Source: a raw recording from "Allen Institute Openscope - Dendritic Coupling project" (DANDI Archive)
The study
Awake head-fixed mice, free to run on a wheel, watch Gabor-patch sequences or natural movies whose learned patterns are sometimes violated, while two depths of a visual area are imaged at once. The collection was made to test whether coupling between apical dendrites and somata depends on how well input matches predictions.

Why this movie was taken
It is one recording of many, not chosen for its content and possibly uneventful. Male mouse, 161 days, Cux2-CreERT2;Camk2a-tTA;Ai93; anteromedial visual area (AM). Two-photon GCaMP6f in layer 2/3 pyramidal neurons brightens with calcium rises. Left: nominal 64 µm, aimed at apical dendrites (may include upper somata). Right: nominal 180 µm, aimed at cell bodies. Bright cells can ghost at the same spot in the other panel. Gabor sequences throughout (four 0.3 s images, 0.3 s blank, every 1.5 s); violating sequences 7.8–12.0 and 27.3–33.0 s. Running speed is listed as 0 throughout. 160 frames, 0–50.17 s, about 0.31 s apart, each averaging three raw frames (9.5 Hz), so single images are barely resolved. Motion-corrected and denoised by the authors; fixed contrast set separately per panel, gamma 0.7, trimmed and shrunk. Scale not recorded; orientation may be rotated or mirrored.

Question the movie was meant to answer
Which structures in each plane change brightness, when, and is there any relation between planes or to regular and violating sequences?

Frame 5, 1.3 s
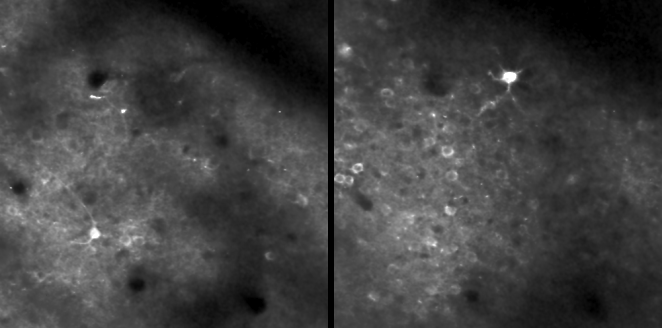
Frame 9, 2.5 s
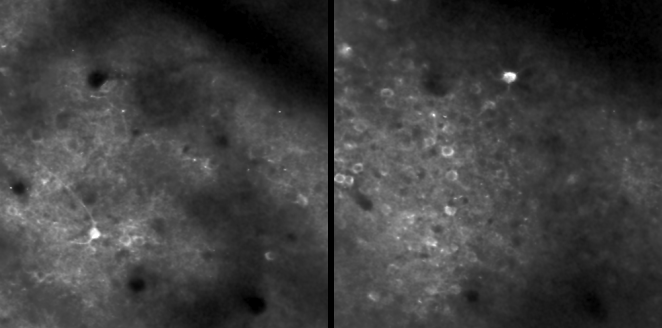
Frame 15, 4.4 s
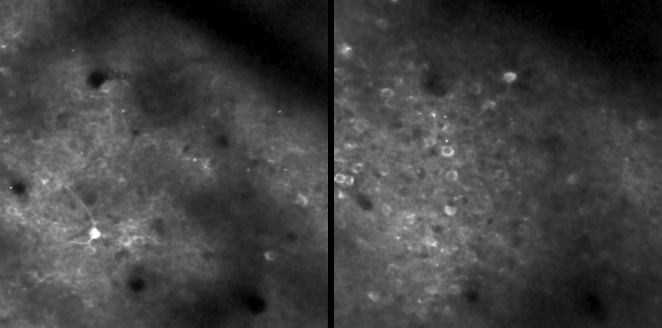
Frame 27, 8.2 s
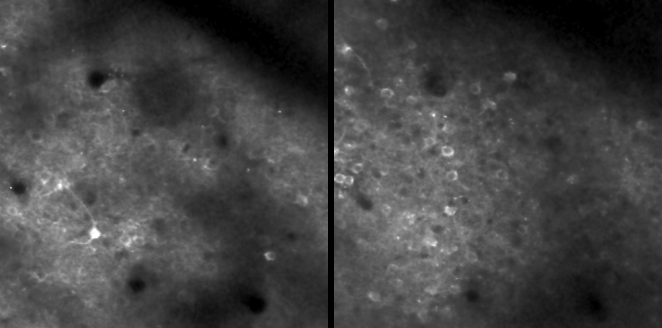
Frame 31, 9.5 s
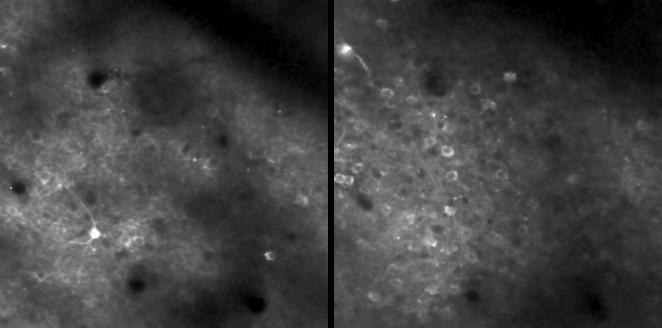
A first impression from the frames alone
Cross-plane coupling looks graded by event size in three separate candidate pairs. Seen: the deep neuron's strong bursts (1.3 and 37.9 s) light the same two displaced shallow processes, but its weaker events (47.6 and 48.9 s) do not clearly do so. The deep spot of a second pair rises modestly near 36.9 s without its segments, then strongly with them at 38.5 s. The spot beside the vessel pairs strongly at 39.4-41.7 s, and a fainter point recurs at the same place at 27.1 and 48.6 s with no obvious shallow partner. Inference: shallow branches load visibly only above a threshold of deep activity, by weak backpropagation or a regenerative threshold. In layer 5 many somatic events fade before the tuft (PMC6974354). The alternative is that small branch signals are lost in bright shallow neuropil.

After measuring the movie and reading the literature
Shallow dendrites miss some weaker deep calcium events
In one mouse, 2 of 6 smaller calcium events that could be measured in deep dendrite spots barely reached a matching shallow branch, and size alone did not decide which, though we could not prove the matched pieces belong to the same cell.

The deciding test could not be run: raw, unclipped, undenoised signals from traced cells over the whole session. What follows concerns three pairs in one movie.

The first reader proposed that shallow branches load with calcium only when the matching deep structure is strongly active. Some small events do fail to reach the shallow plane. Among six smaller-than-largest events in pairs B and C, two fail clearly and four do not. Pair A adds two more weak responses, but they cannot be trusted as biology.

In pair A two bursts light both shallow processes and two weaker events barely do. The soma is clipped during the bursts. The proximal dendrite I used as a check on the true size proved unstable. The spot over the soma in the left panel, probably crosstalk, also falls below proportion, overlapping the shallow point. Large events carry pedestals of about 3 s, which I infer come from the authors' denoiser. Averaging, clipping and denoising could therefore have produced pair A's apparent threshold.

Pair B is the cleanest. At 36.9 s the deep spot rises without its segments. At 31.4 s, an event the reader missed, one segment responds almost in proportion and its sibling about half as much. With clipped pixels removed, the contrast holds for the first segment; for the second the ranges just overlap. The event that spread was briefer, about two frames against four, the opposite of what simple temporal smoothing would favour. It fits preferential spread of bursts, but spike rate was not measured. Two events cannot distinguish a threshold from variable gain.

Pair C goes against a size rule. The 27.1 s event has a gain of about 0.1 and the smaller 48.6 s event 0.6 to 0.7. This rests on a single-frame event, and in a tighter spot the difference shrinks to about threefold. At 39.1 s the shallow site brightened with little deep signal, but its shape differs and it may be another process. The supposed absence of a shallow partner at 27.1 and 48.6 s is wrong: a tiny spot appears both times.

Deep members of B and C are probably dendrites, so these are not soma-to-tuft comparisons. Shared identity is inferred from synchrony. None of five other movies gave a secure repeat.

Loss of small events toward the tuft is known in layer 5, and L2/3 work already allows nonlinear dendritic signals. What remains is an unproven L2/3 example of gain that does not follow event size. Any link to violating sequences is untestable here.

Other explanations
1. Clipping plus denoiser nonlinearity, about 30% as sole cause, and the leading account of pair A. For: soma A is clipped; the left-panel blob over it also falls below proportion and overlaps the point (it may include A's own dendrite); pedestals of about 10 display frames (~3 s) flank large events; a curved ghost relation at (12,50). Against: crosstalk in rec_15985210 is roughly linear; in B the shorter event passes and the longer does not; B and C contrasts survive removal of clipped pixels, except B's second segment. The denoiser itself could not be tested.
2. Linear relation with small events lost in noise, as sole cause: about 5%. Signals that size would have been seen in B and C. For A at 47.6 s it is not excluded once the deep scale is uncertain.
3. GCaMP6f nonlinearity and differing F0: about 30% as an important contributor, not separable. Against as sole cause: the C order reversal.
4. Different cells, or two overlapping processes at C: about 25% for B or C. For: C shape at 39.1 s (r=0.46), C shallow peak one frame late at 27.1 s. Against: trace correlations against shift nulls; but B rests on two shared events.
5. Crosstalk creating the shallow processes: about 2%; displaced by tens of pixels from soma A.
6. Violating sequences: untestable; one B event lies in a violation period, C's 27.1 s event straddles an onset.

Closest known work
Nearest opened: PMC6974354 (passages read). Awake mouse V1 layer 5; about 40% of somatic events attenuate toward the tuft, mostly small ones; 1.4% of tuft events lack somatic ones. Same: small events are lost from deep to shallow. Differs: sparse, reconstructed L5 cells, many events. Left as new here: only an unproven L2/3 example in AM in which a smaller deep event had higher gain than a larger one.
PMC6821494 (passages read): L2/3 motor cortex, Ai93 GCaMP6f; most dendritic events global, independent ones rare, and dendritic signals need not relate linearly to backpropagating spikes. This already allows the variable gain; it differs in area, task and proven identity.
PMC3693071 (passages read): critical spike frequency for dendritic calcium electrogenesis in L2/3 and L5 slices from rat prefrontal cortex; mechanism, not imaging.
PMC6740370 (Waters et al. 2003, supralinear tuft calcium in L2/3) and PMC6672209 (Larkum et al. 2007, L2/3 apical spikes): not openable; titles only, from a check.
PMC10860604 (passages read): context-dependent coupling discussed; no same-cell data.

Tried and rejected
Proximal dendrite as an unclipped scale for soma A: unstable under template and baseline choices, so withdrawn as support. Left-panel blob over soma A as a crosstalk ruler: may include A's own dendrite (best r=0.80). Factorising the C patch: the two shapes were not separated. Bursting neuron at (12,50) as a fourth pair: core clipped and left spots likely crosstalk. Displaced pairs in other movies: mostly single-event matches. Larger parent soma for B and C: none convincing.

